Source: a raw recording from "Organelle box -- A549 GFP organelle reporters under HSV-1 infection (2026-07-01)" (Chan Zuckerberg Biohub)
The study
Live A549 human lung adenocarcinoma cells, each well carrying one GFP-tagged organelle marker, are left uninfected or infected with mCherry-tagged herpes simplex virus 1 (HSV-1) at MOI 3 and imaged on a spinning-disk confocal.

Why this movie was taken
It is one of 16 infected fields with the CLTA marker, alongside 9 uninfected control fields in well A6; the collection records organelles with and without virus. Nobody chose this field for what it shows, and it may be uneventful. Top left: GFP-CLTA (clathrin-coated vesicles), maximum projection that may not span the whole cell depth. Top right: label-free phase, one plane. Bottom left: viral mCherry, which fills infected cells, one plane. Bottom right: Hoechst (DNA), one plane. Seven frames at 0, 3, 6, 9, 12, 15 and 18 h after virus was added; 0.351 µm per pixel. Cells can move, divide or detach unseen between frames. Fluorescence is shown with gamma 0.7 and fixed contrast; the brightest parts can saturate. Bleaching, drift and focus are not corrected. Fields of one well may overlap and are not independent replicates.

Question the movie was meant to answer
Do the clathrin marker, cell shape, DNA stain and viral mCherry signal change over 18 h after virus is added, and if so when and in which cells?

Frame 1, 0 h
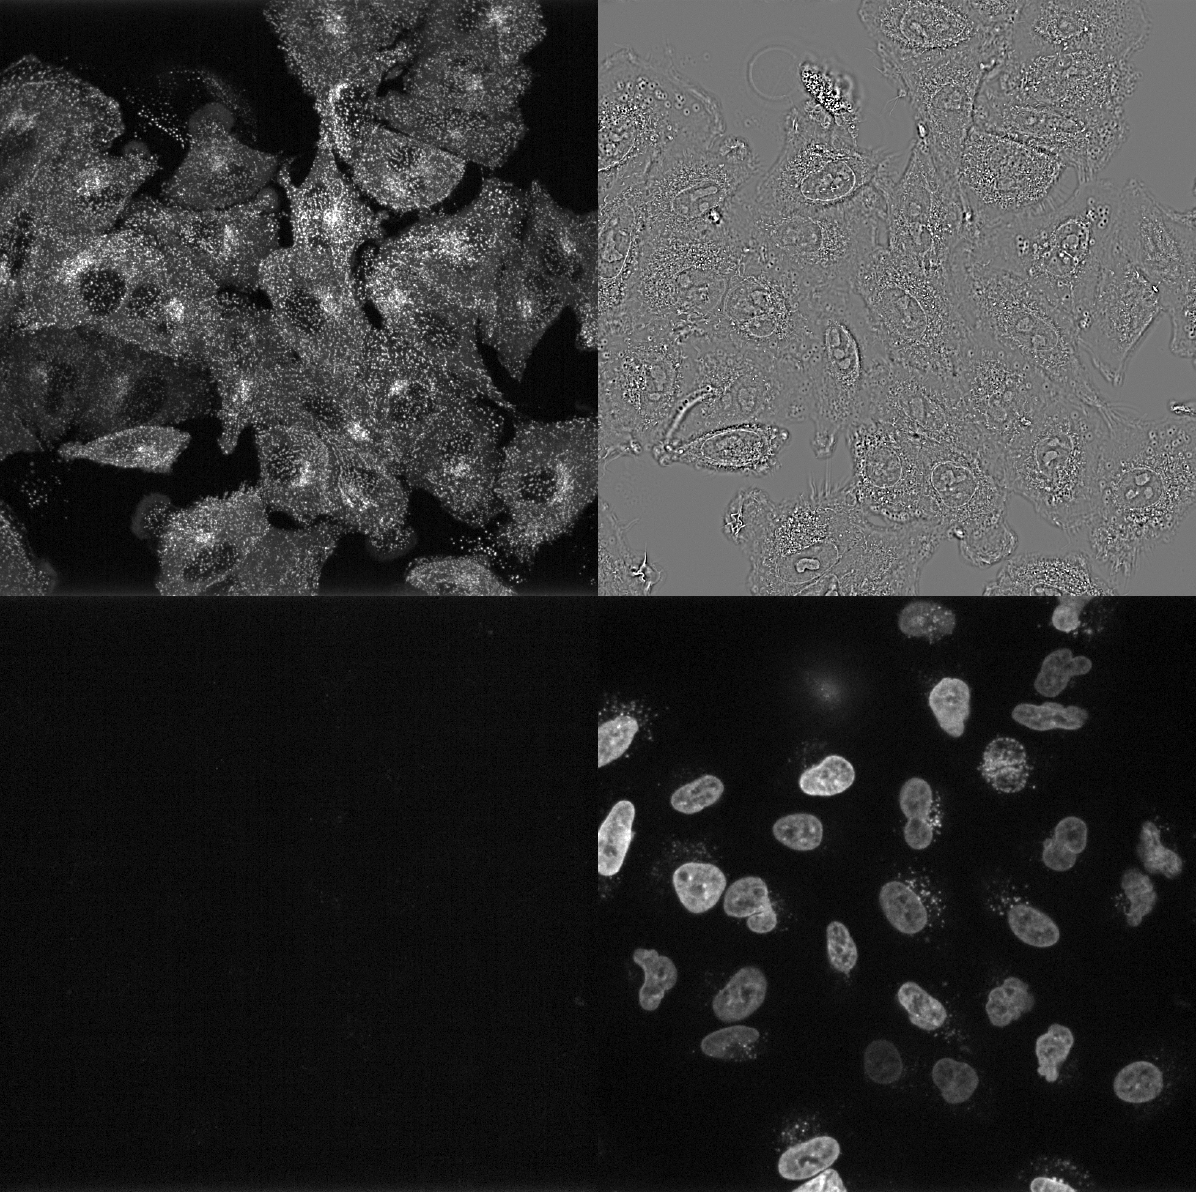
These A549 lung epithelial cells are running ordinary clathrin traffic, with no sign yet of viral gene expression. Clathrin light chain A (CLTA) helps build the coats that pinch vesicles from the plasma membrane during endocytosis and from the trans-Golgi network and endosomes during sorting. GFP-CLTA shows both kinds of site: scattered puncta across the spread cells, probably mostly coated pits and vesicles, and a denser cluster beside many nuclei, probably Golgi and endosomal coats. A few cells, such as the group at the left, carry much less marker, so expression already varies before infection can have acted.

HSV-1 delivers its DNA to the nucleus, where it is transcribed and replicated; in other work this displaces host chromatin, and new virions later use Golgi and endosomal membranes for envelopment. The experiment asks whether that programme disturbs clathrin, nuclei and cell shape. The mCherry signal is at background, as expected before new viral protein accumulates, and it cannot say which cells virus has entered.

Most cells are flat and attached in a loose sheet, with nucleoli visible in phase. Most nuclei are in interphase, several of them lobed; one with speckled, condensed chromatin may be entering mitosis. Hoechst specks beside some nuclei are perhaps dye held in lysosomes, so they are part of the baseline.

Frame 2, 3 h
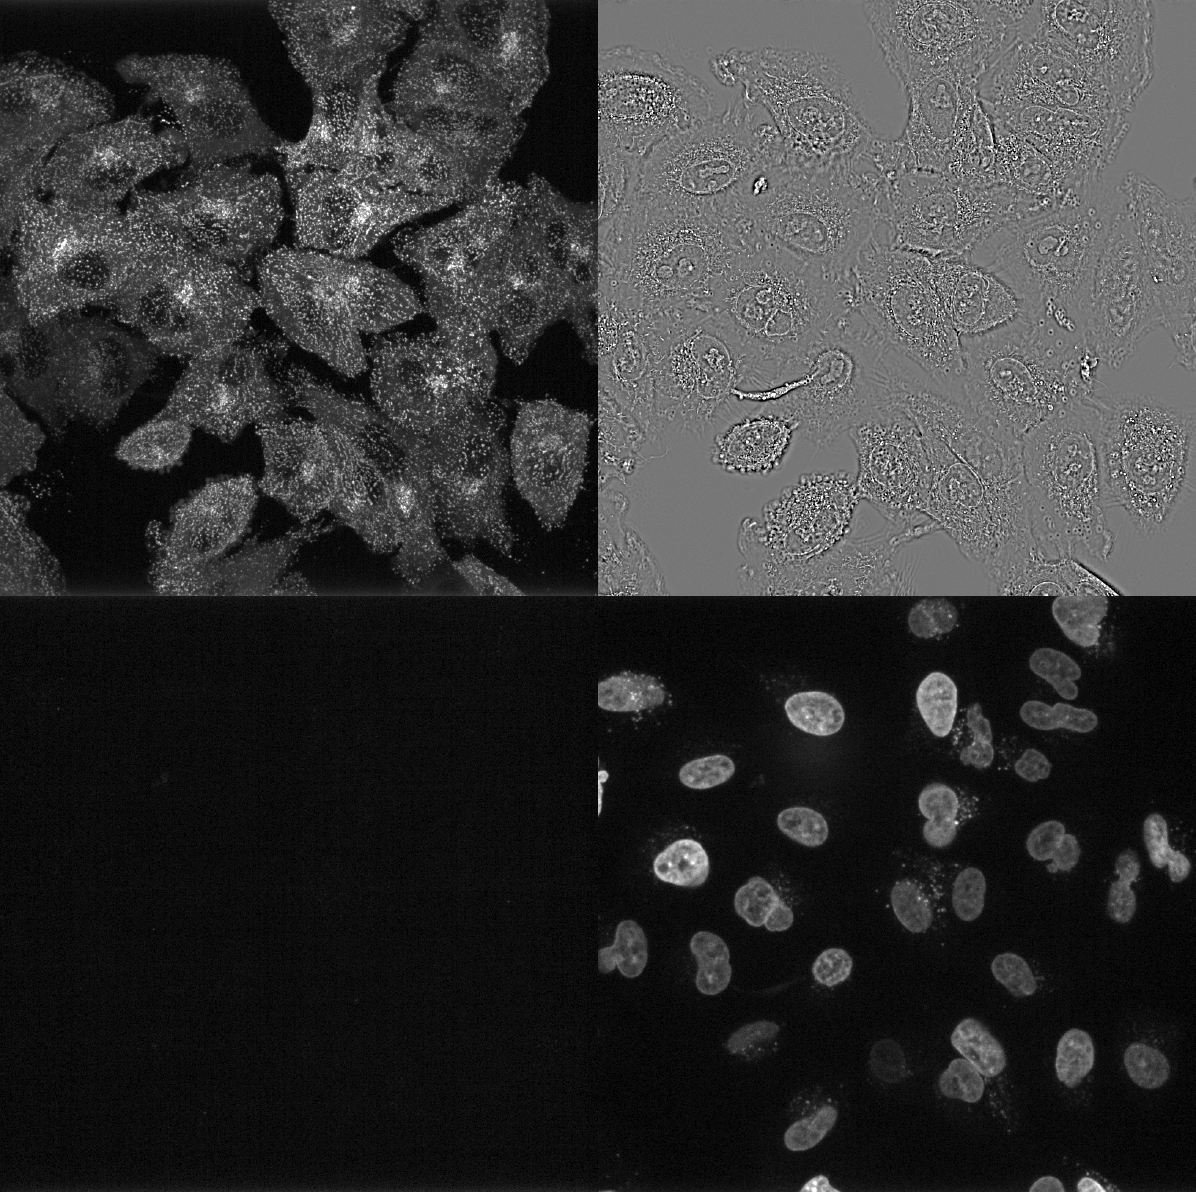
The virus has not yet made detectable mCherry in any cell. Three hours is early for viral protein to build up, so this does not show which cells are infected: virus may already be in many nuclei, transcribing its first genes, and a reporter driven late in the programme would lag further.

The cell with speckled chromatin has probably divided unseen. Its nucleus is gone, and two smaller nuclei with Hoechst specks between them sit nearby, as expected of daughters and in line with the earlier guess of mitotic entry.

Clathrin traffic keeps its baseline layout, with CLTA puncta across the cells and dense juxtanuclear clusters, so Golgi-area coats are not visibly dispersed. The epithelial cells have migrated and rearranged, opening some gaps. A few, at the lower left and right edge, are more compact; this could be early cell rounding or ordinary motility. Interphase nuclei keep textured chromatin and show no clear displacement toward the nuclear edge.

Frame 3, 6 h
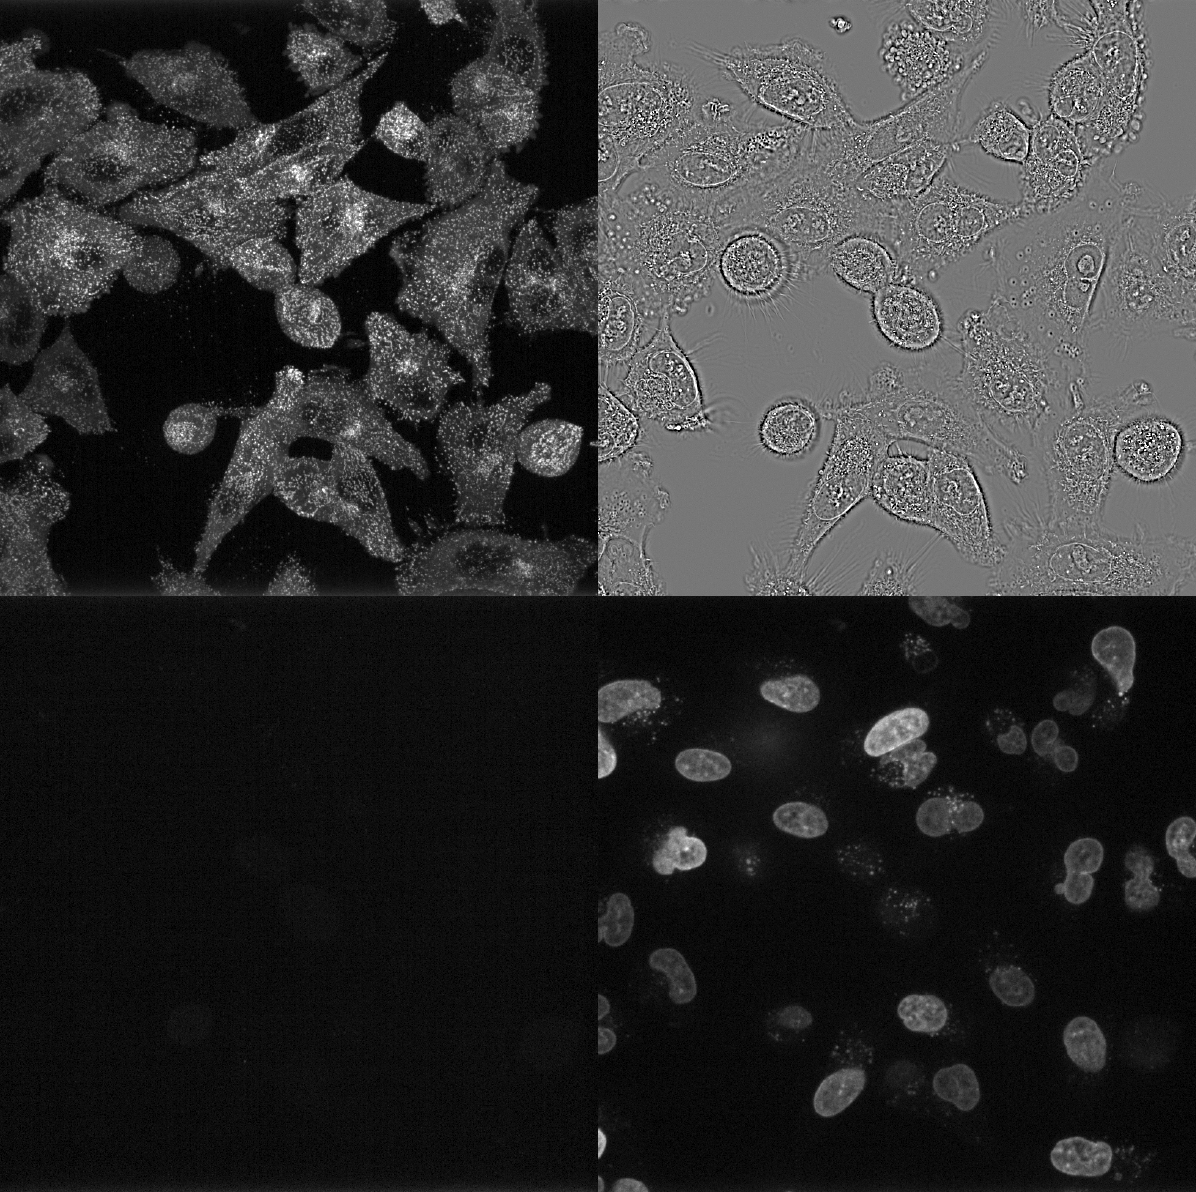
The epithelial sheet is coming apart. Several cells have rounded up and their neighbours have contracted into narrow, tapered shapes, leaving wide gaps and thin retraction fibres where membrane still clings to the substrate. HSV-1 is known to remodel actin and weaken adhesion early, so this is probably the start of its cytopathic effect; the compact cells at 3 h may have been forerunners. Mitotic rounding is less likely for so many cells at once, though most of their nuclei have risen out of the Hoechst plane, so condensed chromosomes cannot be excluded.

Viral mCherry is barely above background, as faint discs matching at least three rounded cells. That may be the first reporter protein, or autofluorescence from thicker cells.

Clathrin coats persist. Spread cells keep CLTA puncta and juxtanuclear clusters, and the denser signal in rounded cells is expected when a thicker cell is projected. In-focus nuclei keep textured chromatin, with no clear viral replication compartment.

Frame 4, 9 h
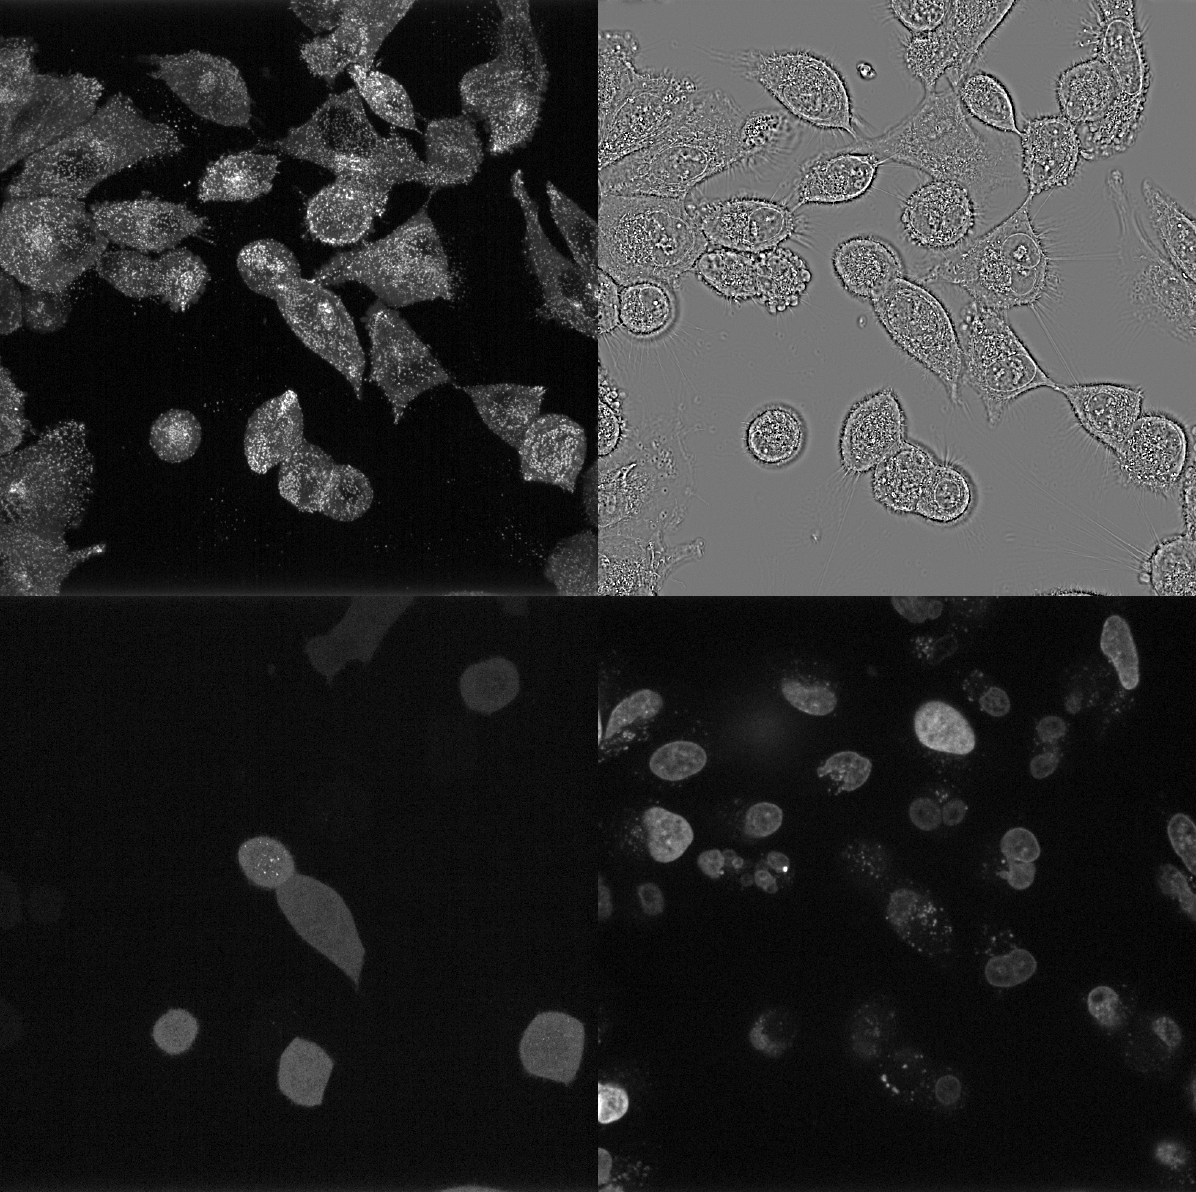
HSV-1 gene expression has now become unmistakable: mCherry fills about six cells, and a spread cell at the upper margin and a few cells at the left edge are weaker. The cells with faint discs at 6 h are among the strongest, about ten times brighter than then, so those discs were probably early reporter rather than autofluorescence. A second set of faint discs now sits at that same threshold, in a central rounded cell and the left cell of the lower trio among others. Cells evidently differ in viral dose or the pace of infection.

Retraction has spread further, stripping most of the sheet into rounded or tapered cells with retraction fibres. Rounding and reporter do not match one to one: within the lower trio only the middle cell is strongly positive and the right cell is at background, while one positive cell that was round at 6 h is now elongated. Rounded negatives may be infected but not yet expressing, or responding to neighbours. The round strong expressor already holds mCherry puncta.

CLTA puncta persist in positive cells, one with a juxtanuclear cluster, so coat assembly has not collapsed. Several nuclei look dim or rim-stained, perhaps from chromatin displacement, though height out of focus could do this. One blebbing pair of bodies at background mCherry holds clusters of small nuclear bodies, possibly apoptosis or a multinucleate cell.

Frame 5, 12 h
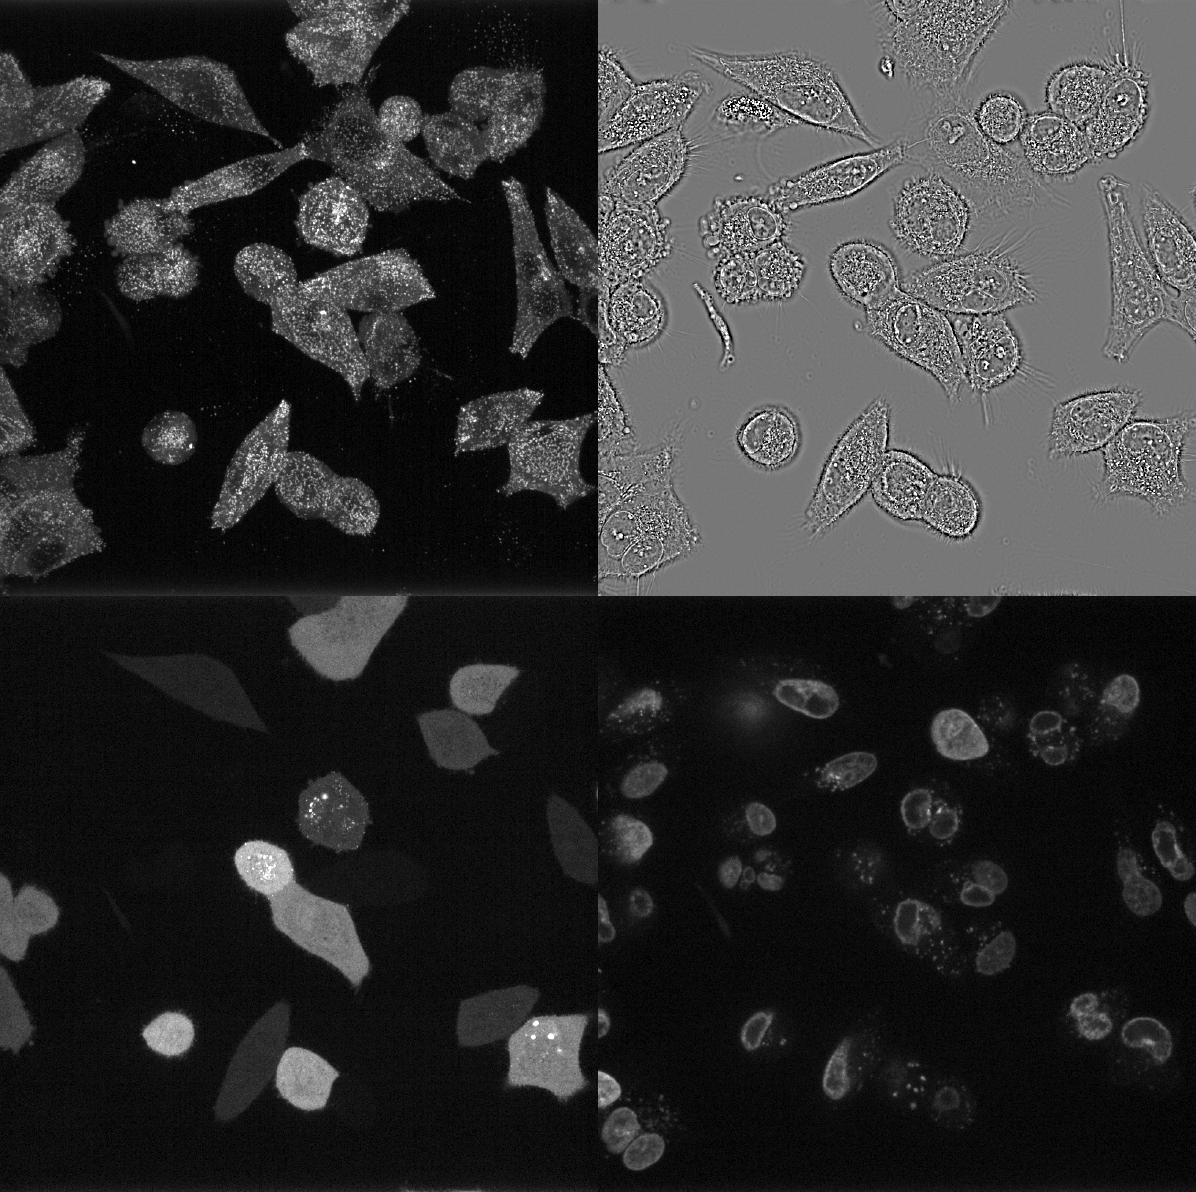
HSV-1 expression has spread through most of the field, and infected nuclei are being reorganised. About fifteen cells now carry mCherry, and the 9 h positives are two to three times brighter. The left cell of the lower trio and the central rounded cell, at the edge of detection at 9 h, are now clearly positive; the right trio cell, at background when already round, now shows a first faint trace. At least some rounded negatives were therefore probably infected before reporter could be seen.

Chromatin has moved to the rim around dark interiors in many in-focus nuclei, most clearly in the weakly positive elongated cell near the top left, textured at 9 h, and in the paired nuclei of the central cell. This is the pattern expected when viral replication compartments displace host DNA to the nuclear periphery [PMC6832731]. The large nucleus of a spread, mCherry-negative cell keeps its texture, strengthening the link.

Rounding is not one-way: the strongly positive lower-right cell has respread into a polygon. Bright mCherry puncta, seen in one strong expressor at 9 h, now also stand out in the central cell and the lower-right polygon, perhaps reporter surviving in lysosomes or viral assemblies. CLTA puncta persist even in strong expressors, with no general loss of coats. The blebbing pair with grouped small nuclei is barely above mCherry background, so it may be infected too.

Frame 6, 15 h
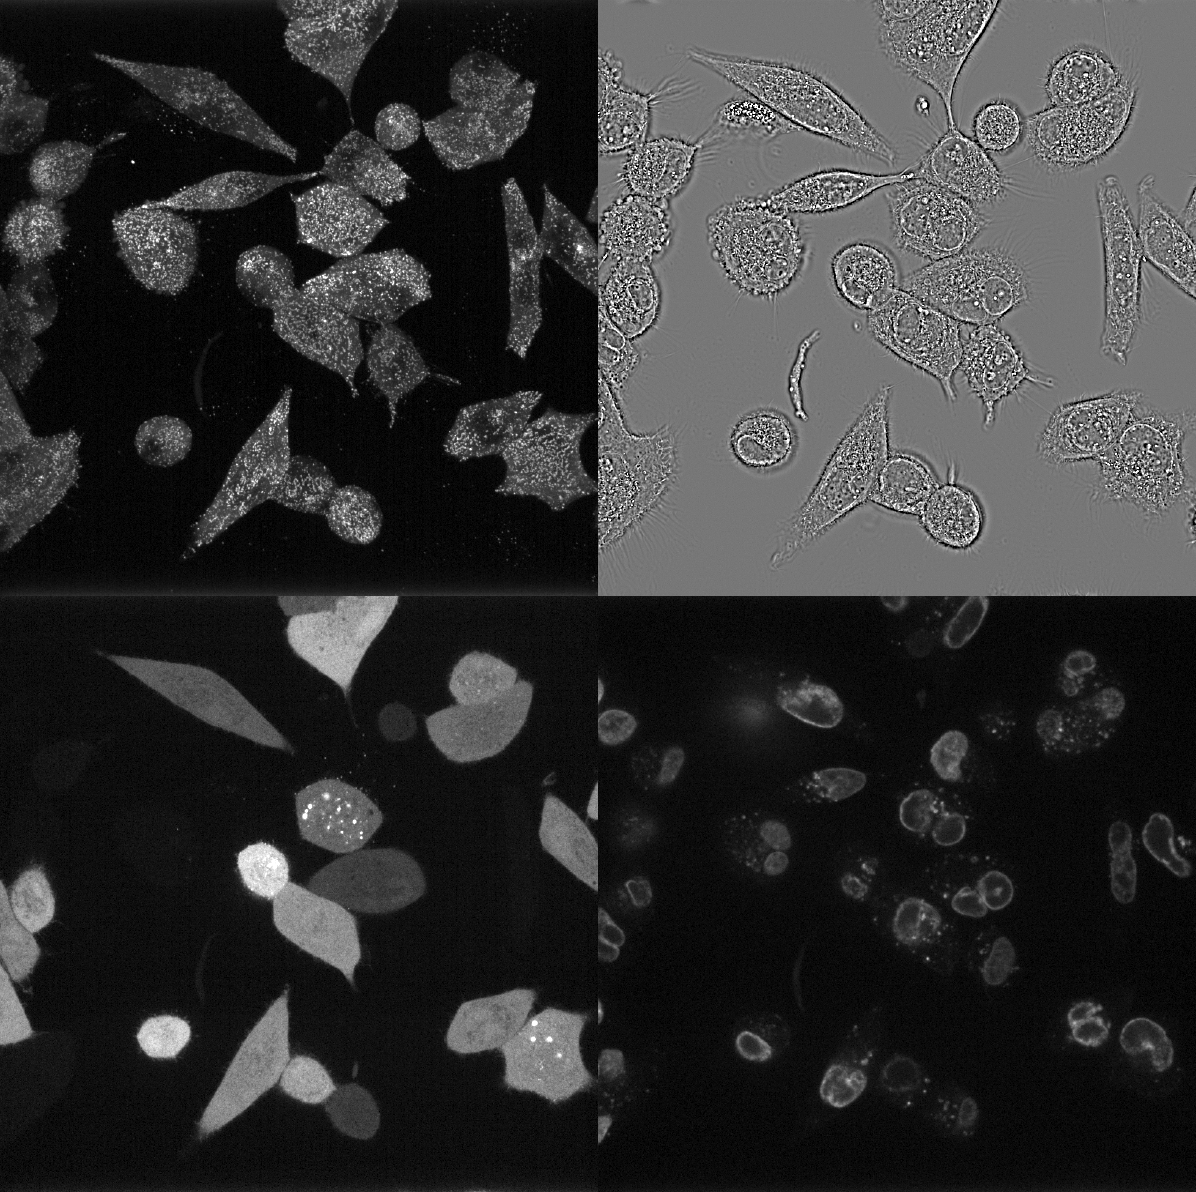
HSV-1 expression is moving from onset toward saturation in the early cells while a late group only begins. Cells that were weak at 12 h, such as the elongated cell near the top left and the left cell of the lower trio, have risen about five-fold, whereas several early expressors gained only 10 to 30%. The right trio cell has gone from a trace to clearly positive, and a small cell near the top that was round and at background at 12 h is now positive, so rounding again came before detectable reporter. Four more cells are just above background: the narrow cell at the right, the spread lower-left cell and two at the left edge. The narrow cell's nucleus is already becoming rim-stained, so chromatin change and first reporter coincide here within the 3 h interval.

The spread cell that lacked mCherry at 12 h has contracted, and its nucleus is smaller and indented with uneven chromatin. Its diffuse reporter is still near background, but mCherry specks lie over it, next to the central cell whose own puncta are larger and more distinct. The specks may have come from that neighbour. Several positive cells keep rim-stained nuclei.

CLTA coats persist, but the central punctate cell has lost its dense cluster and shows scattered puncta, possibly Golgi or endosomal dispersal, though it also changed shape. At the site of the blebbing pair there is now one rounded body with CLTA puncta, grouped nuclei and weak diffuse mCherry, making the apoptosis reading less secure.

